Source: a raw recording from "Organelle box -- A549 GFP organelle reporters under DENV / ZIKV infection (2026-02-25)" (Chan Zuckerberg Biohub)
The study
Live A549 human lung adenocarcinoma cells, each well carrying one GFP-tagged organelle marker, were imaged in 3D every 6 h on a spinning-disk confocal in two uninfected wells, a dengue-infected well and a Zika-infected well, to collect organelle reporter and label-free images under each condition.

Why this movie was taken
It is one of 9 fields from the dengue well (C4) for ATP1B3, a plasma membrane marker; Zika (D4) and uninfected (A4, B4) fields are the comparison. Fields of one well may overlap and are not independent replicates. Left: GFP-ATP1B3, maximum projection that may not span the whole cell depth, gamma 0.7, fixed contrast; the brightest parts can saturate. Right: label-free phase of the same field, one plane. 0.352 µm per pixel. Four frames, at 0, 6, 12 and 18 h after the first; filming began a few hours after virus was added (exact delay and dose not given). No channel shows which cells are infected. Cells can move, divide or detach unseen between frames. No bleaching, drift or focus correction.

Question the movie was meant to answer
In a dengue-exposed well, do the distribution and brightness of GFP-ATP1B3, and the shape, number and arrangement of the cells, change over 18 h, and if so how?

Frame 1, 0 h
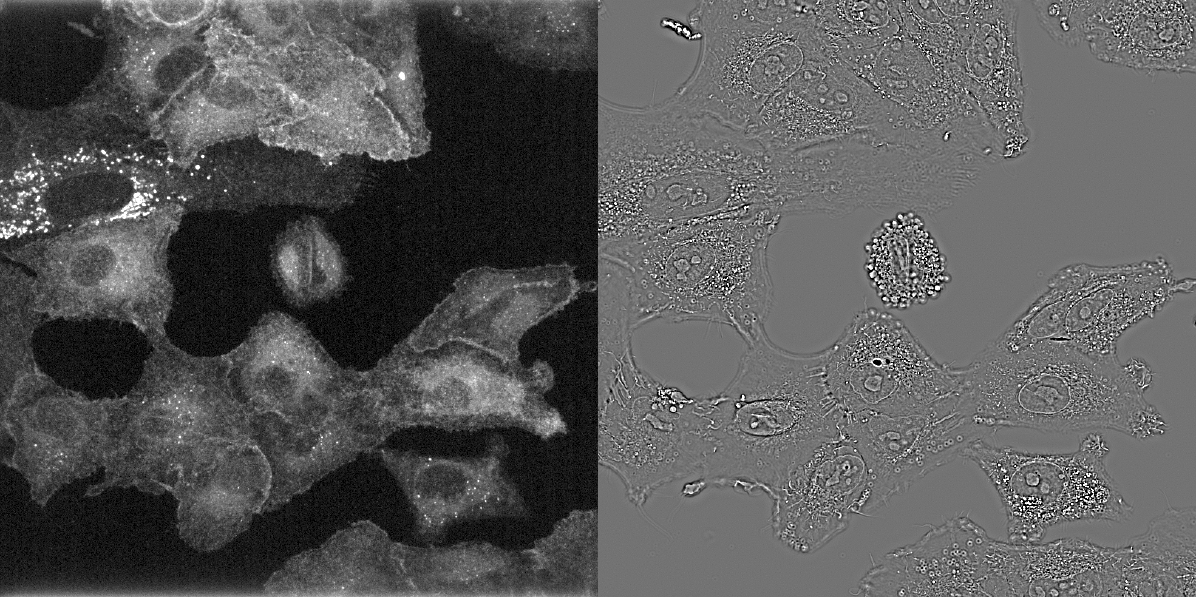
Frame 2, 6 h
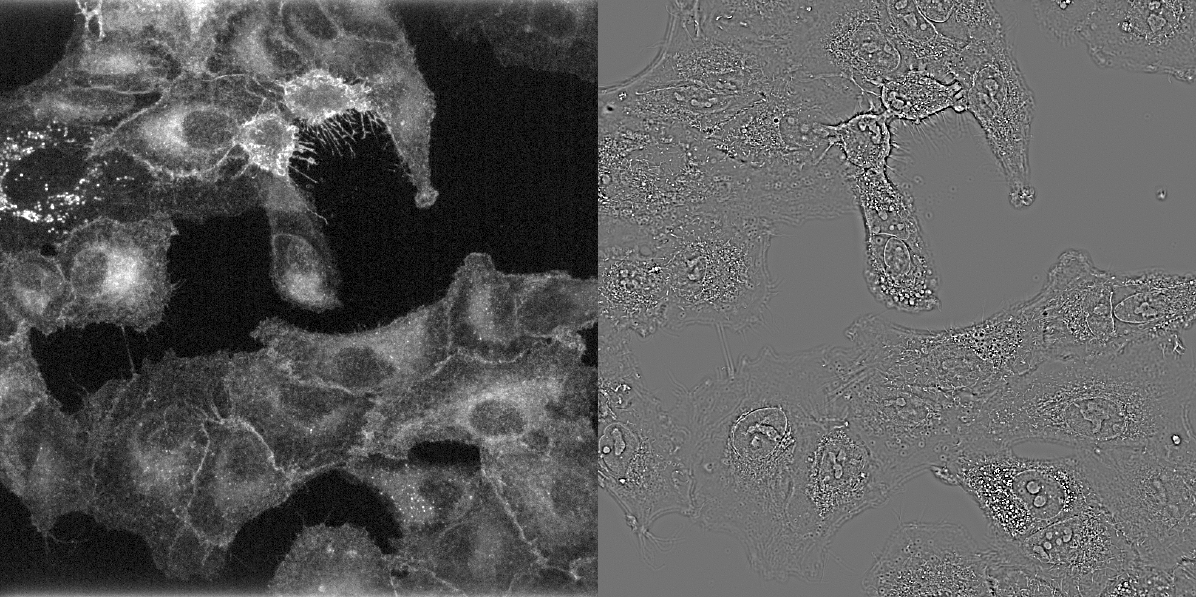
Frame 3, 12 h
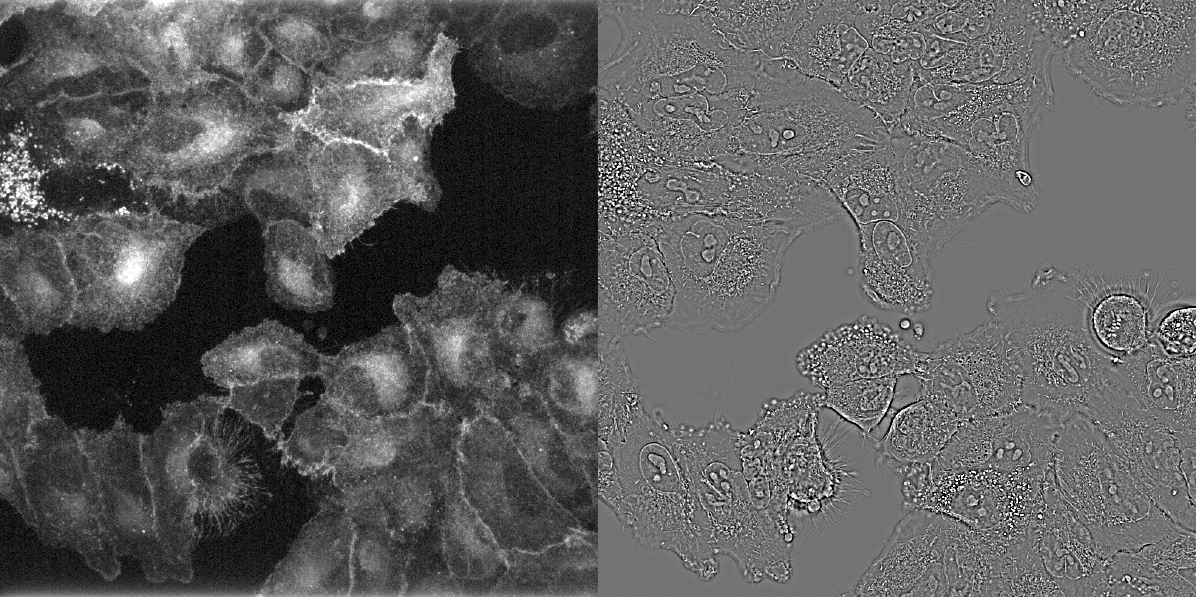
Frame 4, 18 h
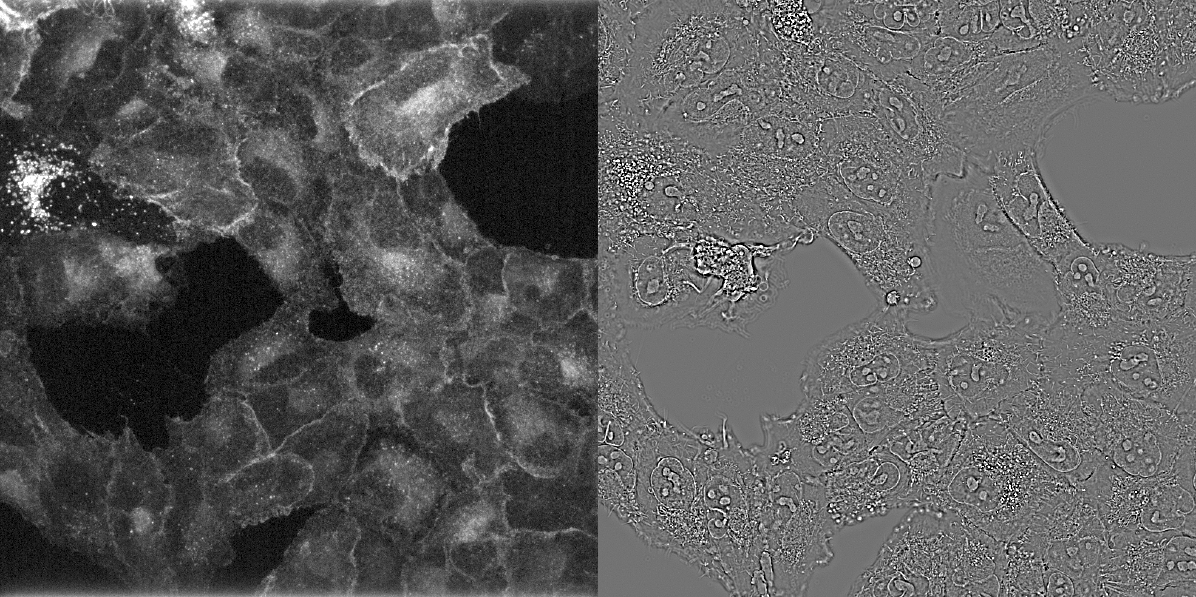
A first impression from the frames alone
ATP1B3 dims across the sheet between 12 and 18 h, after a widespread juxtanuclear glow at 12 h. Seen: many cells show a juxtanuclear ATP1B3 pool at 12 h, and by 18 h both this glow and the general surface signal are weaker while borders persist. My earlier measurements gave about 20% loss here, 3-7% in three uninfected fields, and about a third in another dengue field and in a Zika field. Known: the β subunit is made in the ER and delivered through the Golgi, and flaviviruses remodel ER membranes. Inference: reduced synthesis or delivery, with the Golgi-like pool draining, would lower both signals together; a late export block alone should instead have kept the juxtanuclear pool. Cell flattening and focus or well differences remain live alternatives.

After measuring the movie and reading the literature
Sodium-pump tag fades in virus-exposed wells
In 4 of 4 fields of lung cells exposed to dengue or Zika virus, and in neither of 2 unexposed fields, average glow from a tag on part of the sodium pump fell by about a fifth to a third between 12 and 18 hours, though with one well per virus the cause is untested.

What cannot be settled comes first. There is no infection channel, one well per virus and only a maximum projection, so the cause of the dimming is untested. My one internal brightness reference also failed: a large ZIKV_6 cell changed by -3% in a box but by -23% in a disc.

ATP1B3 is a beta subunit of the sodium pump, made in the ER and sent through the Golgi to the surface (established). The reader reported a juxtanuclear glow at 12 h in a dengue-exposed field, then a loss of glow and surface signal by 18 h, and inferred falling supply with a draining pool.

The field-level loss is seen. Mean signal falls 20-29% from 12 to 18 h in 4 of 4 exposed fields and changes by 0 and -2% in two uninfected fields; field totals go to 0.70-0.86 against 1.05 and 1.21. In tiles covered at both times, 153 of 190 exposed tiles darken against 71 of 117 uninfected. Hand-matched cells darken in 10 of 10 exposed and 4 of 7 uninfected cases, so dimming of a single cell is not specific. At the highest threshold the effect shrinks to 0.93 and 0.92 in DENV_8 and ZIKV_6, and timing differs: ZIKV_6 falls from the start, DENV_8 from 6 h.

Could the projection produce it? Partly. Thinning cells lower a maximum projection. Spreading alone is unlikely, since uninfected fields spread without dimming and one isolated DENV_0 group loses 41% from 6 to 18 h at similar area, but thickness was not measured. Blur and bleaching fit poorly.

The pool story is weaker. Juxtanuclear pools occur in uninfected cells too. In the main field the core/ring ratio is 1.99, 2.01 and 1.88 at 6, 12 and 18 h with overlapping ranges, so the core falls with its surroundings. Only ZIKV_6 shows clear relative retention, 1.71 to 2.37.

The best explanation, inferred, is supply falling behind turnover. The nearest paper I opened shows dengue repressing host translation in A549 cells and Zika in Huh7; another shows ER gathering into perinuclear compartments, which might add capture in Zika. What is left as new is a fall of ATP1B3 itself, if infection causes it; I found no report of that, and the record reports none. Replicate wells with a viral antigen stain and depth-integrated signal, comparing infected cells with uninfected neighbours, would decide.

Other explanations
1. Well, plate-position, density or illumination difference unrelated to virus (about 20%). For: one well per virus; no internal brightness standard survives. Against: two viruses in two wells go the same way and two control wells do not; background is stable at 24-34, though that does not monitor laser power.
2. ER or Golgi retention with surface turnover (about 20%). For: ZIKV_6 ratio 1.71 to 2.37 and compact bodies beside nuclei. Against: in 3 of 3 dengue fields the core falls as much as the ring or more from 12 to 18 h.
3. Flattening, thinning or projection depth (about 15%). For: only projections are available, and exposed cells could thin without spreading. Against: A4_3 spreads most (covered fraction 0.67 to 0.82) without a fall in its field mean; the DENV_0 group dims at similar area.
4. Faster removal and degradation (about 10%). Not testable without a pulse-chase.
5. Focus (under 10%). Against: fine GFP detail 0.106 to 0.116 in the main field and phase texture not blurred.
6. Bleaching (under 5%): control wells on the same schedule keep their means.
7. Changing cell content of the field (about 5% as sole cause). Against: 10 of 10 hand-matched exposed cells darken, but so do 4 of 7 controls.

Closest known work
Nearest opened: PMC5225315. Dengue and Zika repress host translation, dengue also in A549; polysomes at 18-36 h, puromycin loss per cell at 24-48 h in Huh7. Same: viruses, cell line, direction. Differs: measures translation, not ATP1B3 or a surface protein. Left as new: a fall of tagged ATP1B3 itself, if it is due to infection.
- PMC10754076 (opened): ER concentrates in perinuclear replication compartments from about 16 h in Zika-infected HeLa; dengue in a supplement. The Fig. 1 caption and text describe clusters like the ZIKV_6 bodies. Differs: ER marker, no surface cargo.
- PMC9456234 (opened): ATP1B3 nearly absent in sperm lacking EMC10. PMC6521869 and PMC6609633 (not opened; abstracts): flaviviruses use EMC. A lead only.
- PMC7202638 (opened): membrane-associated proteins fall in JEV/WNV-infected neuroblastoma cells; ATP1B3 not in the passages read.
- PMC7363852 (opened): pump inhibitors block Zika; no pump loss in the passages read.
- PMC11274427 (not opened; abstract): H. pylori lowers surface Na,K-ATPase.

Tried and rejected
- Stable bright cell as illumination control: withdrawn. -3% with a box, -23% with a disc.
- First blob detector marked many junctions; replaced by a check (a check failed). Counts are not used.
- Selective draining: core and ring both fall in dengue; ratio ranges overlap.
- 12 h-specific glow: ranges at 6, 12 and 18 h overlap; pools also in uninfected cells.
- Saturation (0.2% or less, main field), offset change and blur as causes.
- Not done: infected versus uninfected neighbours, depth-integrated signal, full tracking, blinded cell choice; DENV_2, ZIKV_7 and second control fields (opening limit). A search on pump turnover was refused.

